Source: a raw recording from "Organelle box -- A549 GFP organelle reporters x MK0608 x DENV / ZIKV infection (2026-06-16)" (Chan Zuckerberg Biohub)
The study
Live A549 human lung adenocarcinoma cells carrying one GFP organelle marker and one mCherry virus reporter are filmed with or without virus, and with the antiviral MK-0608 (blocks viral genome replication) or its solvent DMSO.

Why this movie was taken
It is one of 9 fields of the uninfected, drug-treated control (MK-0608, 30 µM), to be compared with uninfected DMSO and with dengue-infected wells with drug or DMSO. Top left: GFP-TOMM20, mitochondrial outer membrane (maximum projection, perhaps not the full cell depth). Top right: label-free phase, one plane. Bottom left: mCherry reporter pAL40, a dengue infection sensor; from general knowledge, such sensors sit in the endoplasmic reticulum and move to the nucleus when viral protease cuts them. Bottom right: merge, GFP green, mCherry magenta. Spinning-disk confocal, 0.353 µm per pixel. Only 4 frames, at 0, 6, 12 and 18 h after the first; cells can move, divide or detach unseen between them. When drug was added is not stated. Display gamma 0.7, fixed contrast, bright parts may saturate; no correction for bleaching, drift or focus. Fields of one well may overlap. Chosen without regard to content; it may be uneventful.

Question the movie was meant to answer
Without virus but with MK-0608, do the mitochondria, the sensor's location and brightness, or the cells' number and shape change over 18 h, and if so how?

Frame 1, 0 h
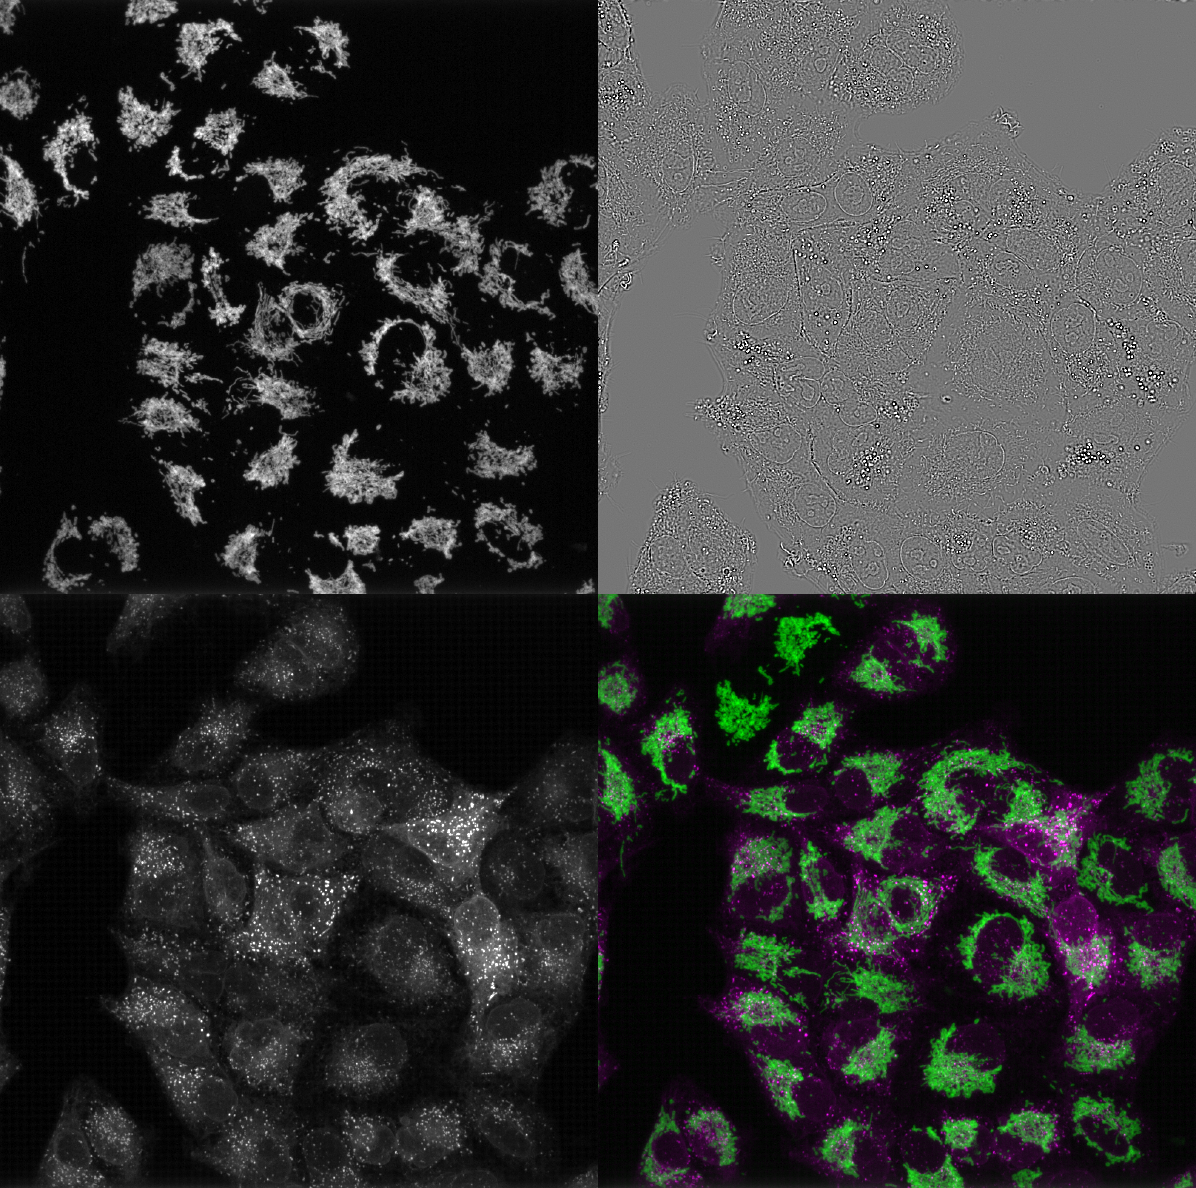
These A549 cells, a lung adenocarcinoma line, grow as a flat epithelial island with open edges. GFP-TOMM20 marks the outer membrane of their mitochondria, which constantly fuse, divide and travel along microtubules. MK-0608 is an adenosine analogue that host kinases convert to a triphosphate, which stops the viral RNA polymerase. With no virus here, any effect must come from the drug or from culture itself. Mitochondria are a sensible place to look, because some related 2'-C-methyl nucleosides are known to be used by the mitochondrial RNA polymerase.

At this point the cells look healthy. They are spread and in contact, with smooth nuclei and clear nucleoli, and no obvious rounding or blebbing. Most mitochondria form dense tubular networks beside or partly around the nucleus, with a few short pieces farther out, so there is no widespread fragmentation. Refractile granules clustered in some cells are probably lipid droplets or other vesicles.

The sensor differs greatly between cells and is nearly absent from a few, suggesting uneven expression. It appears as cytoplasmic haze plus puncta, perhaps reporter in lysosomes, where mCherry resists degradation, or aggregates. Nuclei are generally no brighter than the surrounding cytoplasm, as expected without viral protease. Since drug timing is unknown, this may not be a pre-drug baseline.

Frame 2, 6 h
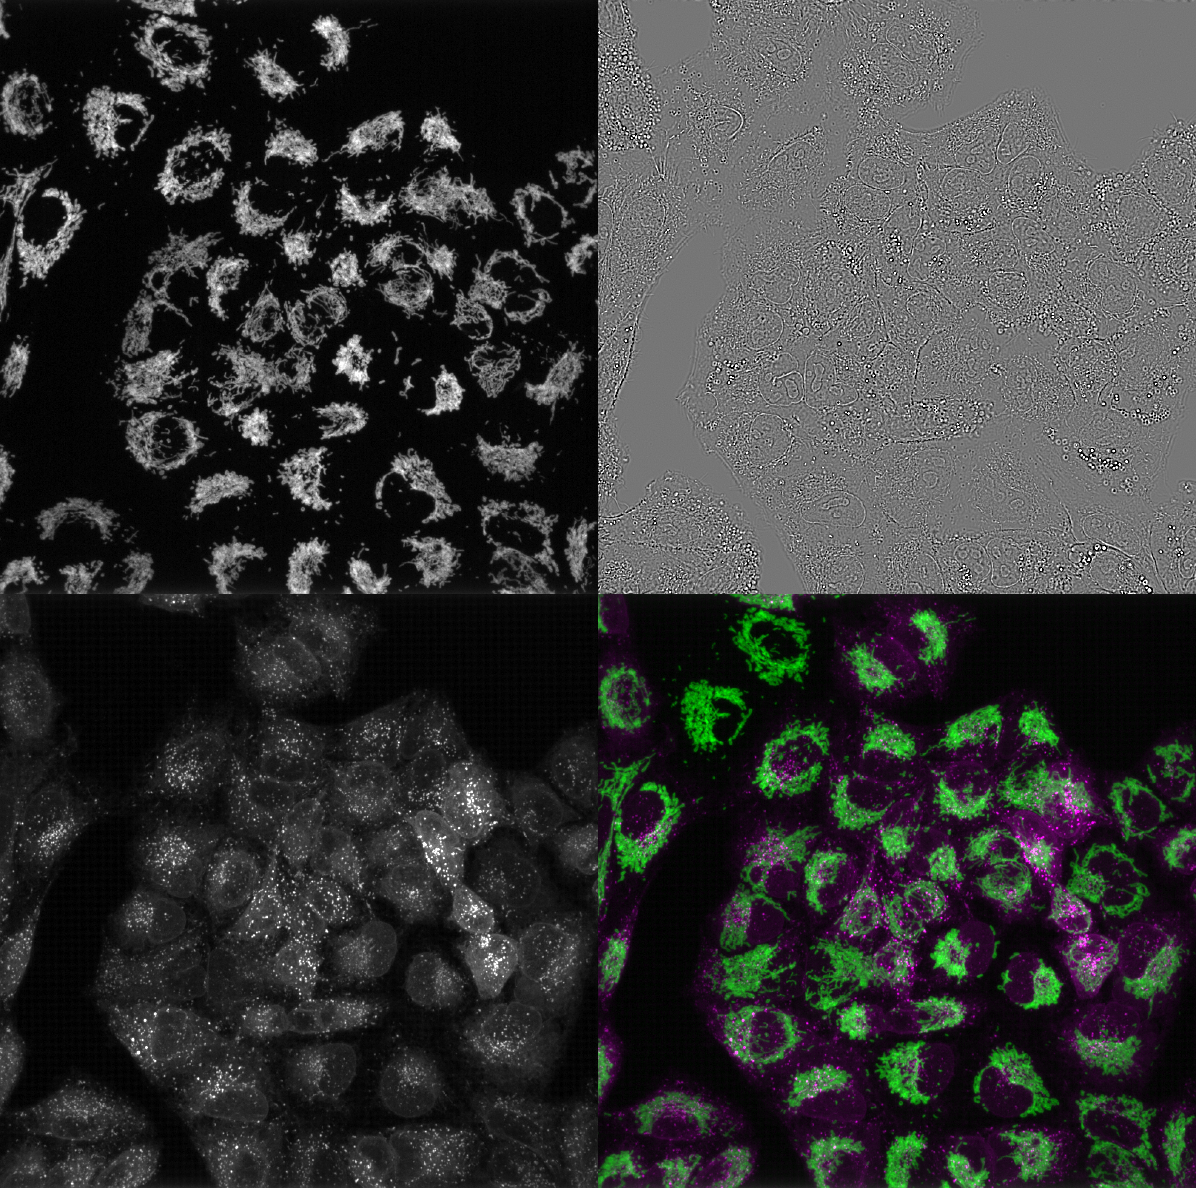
The island has become more crowded while its cells keep migrating and reshaping, so six hours in this medium has not visibly harmed them. More separate TOMM20-marked networks are packed into its interior, several small and compact, and the group of strongly sensor-expressing cells now looks like three or four rather than two or three. Division probably contributed, since daughters inherit both reporters, but no mitosis was caught and cells may also have moved in. The upper margin has a broad spread sheet, and cells along the left side have shifted or entered.

Mitochondria remain mainly tubular, so outer-membrane shape gives no sign of widespread fragmentation. More networks now encircle or lie over a nucleus, and some cells have extra short peripheral pieces, probably ordinary remodelling as cells move. This does not test mitochondrial transcription or respiration.

The sensor remains cytoplasmic and punctate, without general nuclear accumulation, as expected without virus. Only the DMSO control can separate drug effects from normal growth.

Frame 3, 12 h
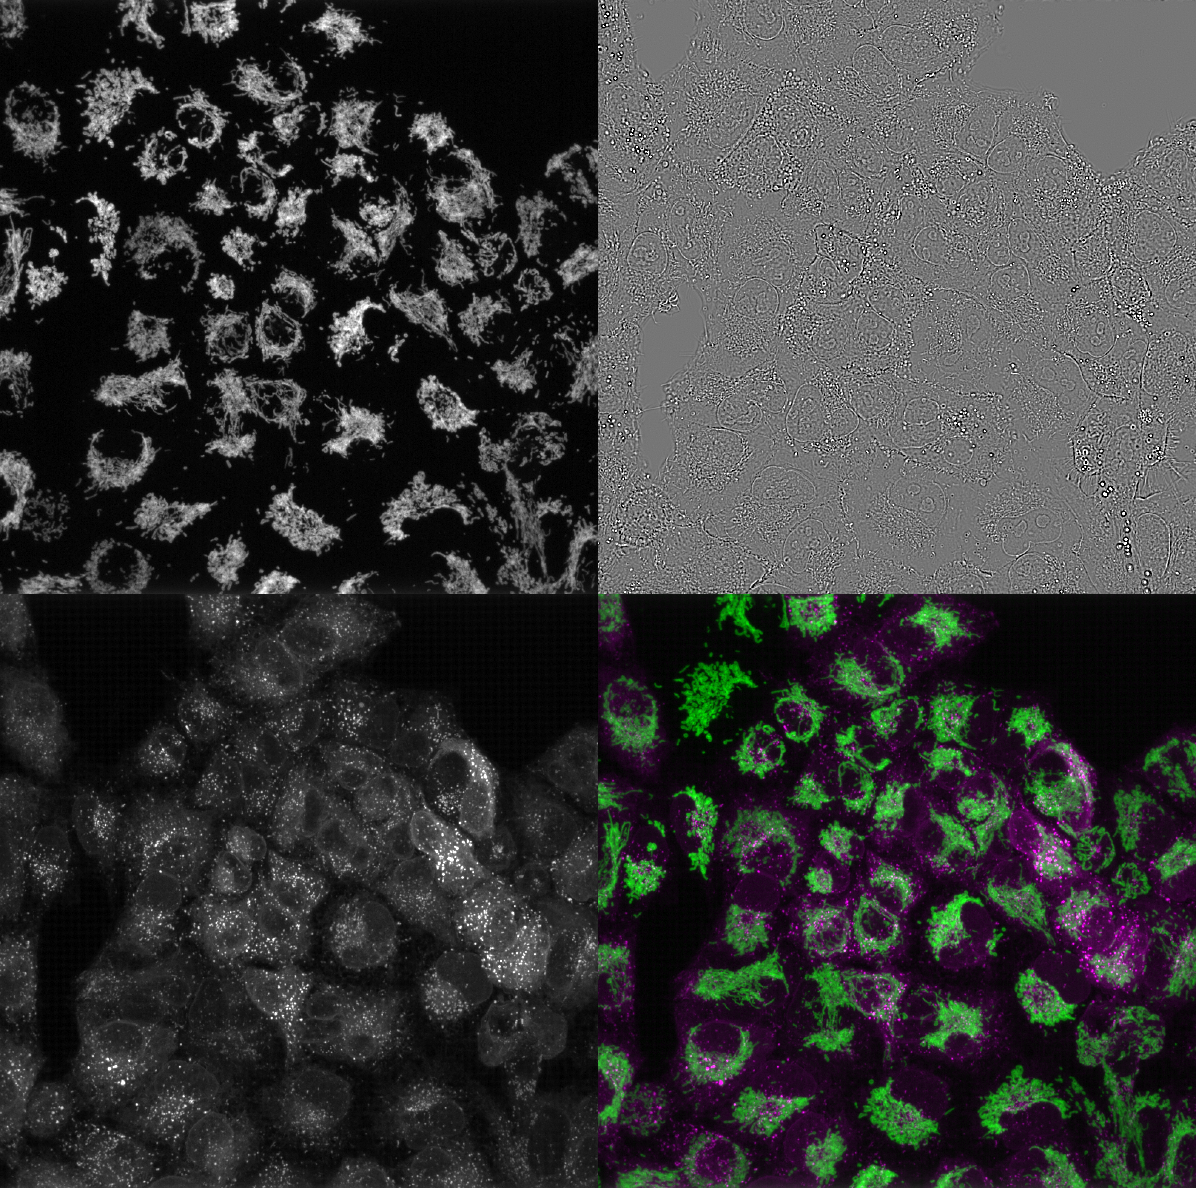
The epithelial sheet is closing its gaps: cells from the island and the neighbouring group on its left have spread toward each other, so the bare channel between them is now mostly covered, with only small openings left. The upper margin has also filled in, while open ground remains at the upper right. Continued migration and probably division drive this, though no clear mitosis is caught. A few small, sharply outlined cells, including a touching pair inside the island, could be recent daughters or cells being squeezed, but there is no widespread rounding or detachment.

Mitochondria remain mostly tubular. Some cells, notably two on the left, have shorter, chunkier pieces, while near the lower right mitochondria line up along an elongated cell region, probably following microtubules. This variation is local rather than the population-wide fragmentation expected from general mitochondrial stress.

The sensor keeps its haze and puncta. In the strongly expressing cell at the upper right edge of the island, the nucleus is less than half as bright as the cytoplasm wrapped around it, supporting the absence of viral cleavage. The much darker nucleus this cell curves around belongs to a dimly expressing neighbour. The bright cluster persists at the same strength, while ordinary cells have become roughly a fifth brighter since 6 h, probably because crowding makes them thicker or reporter accumulates.

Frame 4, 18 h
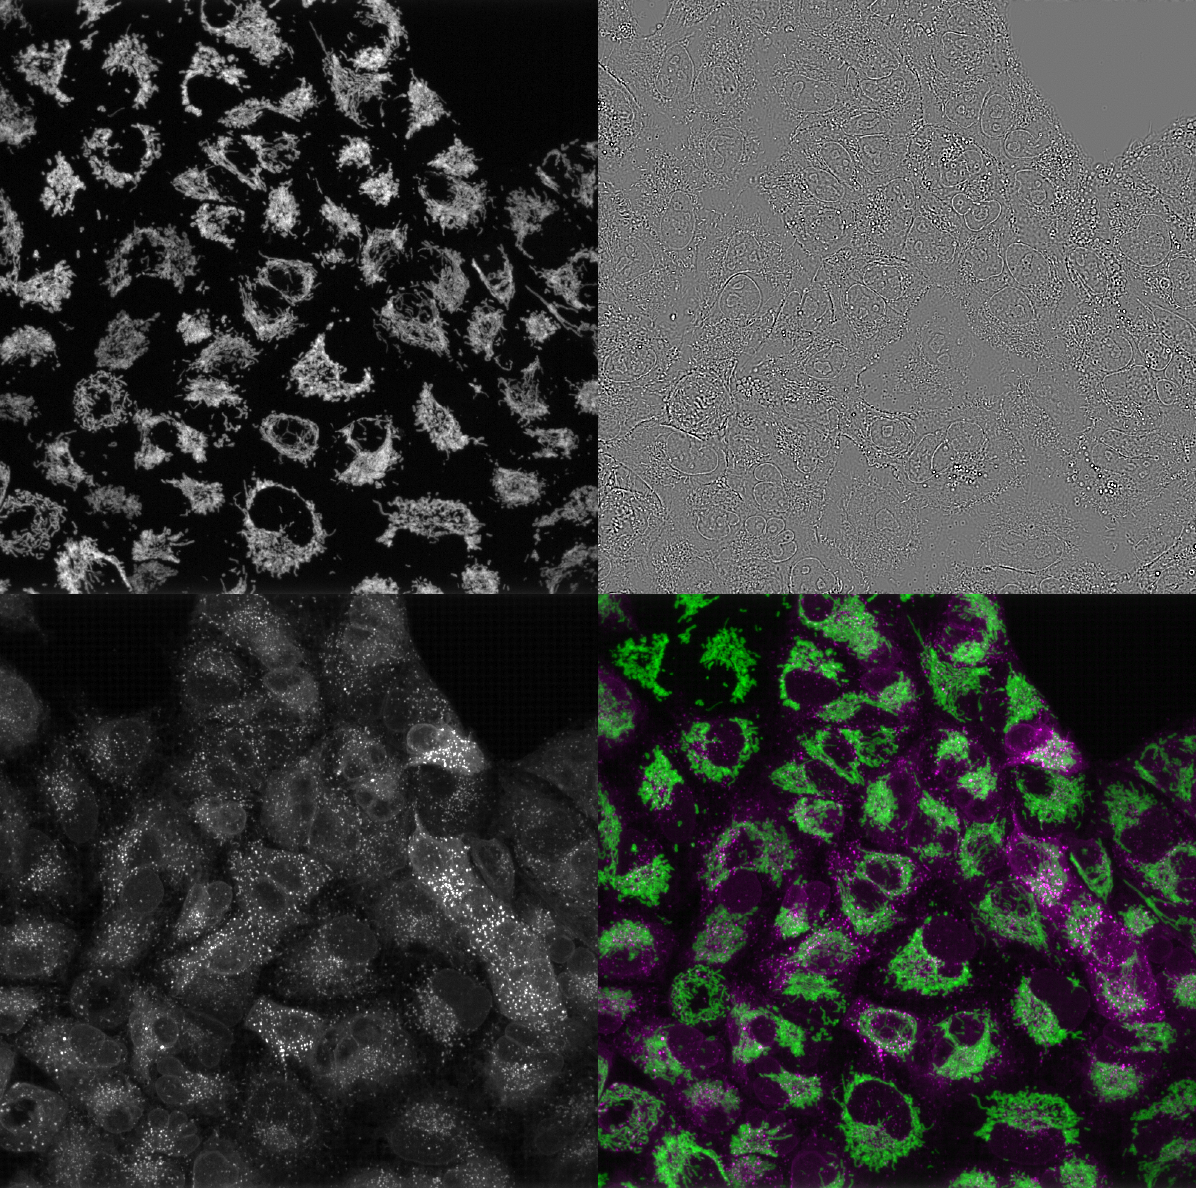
The cells have nearly completed the sheet, and division is now caught directly. Two cells on the left have rounded up to roughly 20 µm across with sharp outlines. Each has a central zone from which both sensor and mitochondria are excluded, with no nuclear outline, as expected when condensed chromosomes and spindle occupy the middle. They are probably in prometaphase or metaphase, although chromosomes are not labelled. Their loose, open TOMM20 networks therefore fit mitosis, when kinases drive mitochondria to fragment and disperse for inheritance [PMC8595210], rather than drug stress. The last gaps on the left are covered and upper-margin cells have spread outward, leaving mainly the upper-right ground open. No wave of detachment is visible, so the uninfected, drug-treated population keeps dividing and spreading.

Elsewhere mitochondria stay mostly tubular. A large cell near the bottom has a network wrapping its nucleus, and the bundle at lower right has dispersed or moved away. Another cell low in the field has a nucleus split into several lobes, perhaps left by a faulty earlier division.

The sensor remains punctate and uneven, and most of its bright cells still lie in a chain. Several nuclei look smoothly filled, but only about as bright as the cytoplasm beside them, and nuclear rims are visible. Without virus, this is probably background reporter and cell thickness, with the rim fitting reporter in the nuclear envelope, which is continuous with the endoplasmic reticulum.

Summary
These uninfected A549 cells kept building an epithelial sheet in MK-0608 for 18 h. At 0 h they formed an island with open edges. By 6 h its interior was more crowded, by 12 h the channel to the neighbouring group had mostly closed, and by 18 h the main open ground was at the upper right. Cells covered about 85% of the field at 0 h and 95% at 18 h, and TOMM20-marked networks rose from roughly 45 to 70. Division contributed: at 18 h two rounded cells appear to be in mitosis. Inward migration probably added more.

Mitochondria keep their form by balancing fusion, fission and transport along microtubules. They stayed mainly tubular, shifting between compact clusters, crescents and rings around nuclei. Chunkier pieces at 12 h were confined to a few cells, and the loose networks at 18 h belong to the two mitotic cells.

With no viral protease to cut it, the sensor should stay outside the nucleus. It remained largely cytoplasmic haze and puncta with faint nuclear rims, uneven between cells, and its brightest cells lay in a chain from 6 h onward.

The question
The movie answers partly. Cell number in the field rose by about half, and cells spread into gaps (compare 0 with 18 h), without widespread detachment. Mitochondrial arrangement changed cell by cell, but small separate pieces stayed at about 3% of the TOMM20 area throughout, so there was no population-wide fragmentation. Sensor in ordinary cells brightened by about a third over 18 h, while the brightest cells did not. Faint smooth nuclear signal was present from 0 h and stayed close to that of nearby cytoplasm. In one dengue-infected DMSO field at 18 h, most nuclei were instead more than ten times brighter than their surroundings, so no relocation of that kind occurred here, though a subtle change cannot be excluded.

One uninfected DMSO field filled in similarly (80 to 98% covered, networks up by half) and its sensor brightened as much. Nothing seen here therefore needs MK-0608 to explain it, but one field cannot exclude a modest effect. That needs the remaining DMSO fields and the dosing time. Tubular outer membranes also do not prove normal mitochondrial transcription or respiration.

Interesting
1. Some cells, notably at the upper left, show strong TOMM20 but almost no sensor in every frame. They may have lost or silenced the reporter, and infection there could go unscored. I am confident of the pattern, not its cause. Sorting and regrowing them, then staining infected cells for viral antigen, would test it.

2. Refractile granule clusters are prominent at 0 h and fewer by 18 h. Cells may be consuming lipid droplets, which matter because dengue-induced autophagy is reported to deplete droplet triglycerides [PMC3185800]. Confidence is low, since another field of this well showed no net loss between 0 and 18 h, and flatter cells or another focal plane could hide them. A lipid dye with z-stacks, in drug and DMSO, would test it.

3. Sensor puncta often gather beside the nucleus where mitochondria also cluster. This could be lysosomes near the microtubule-organising centre. Confidence in the shared location is moderate, and in lysosomes low, because projected signals can overlap without contact. LAMP1 and pericentrin staining, and nocodazole to depolymerise microtubules, would test it.

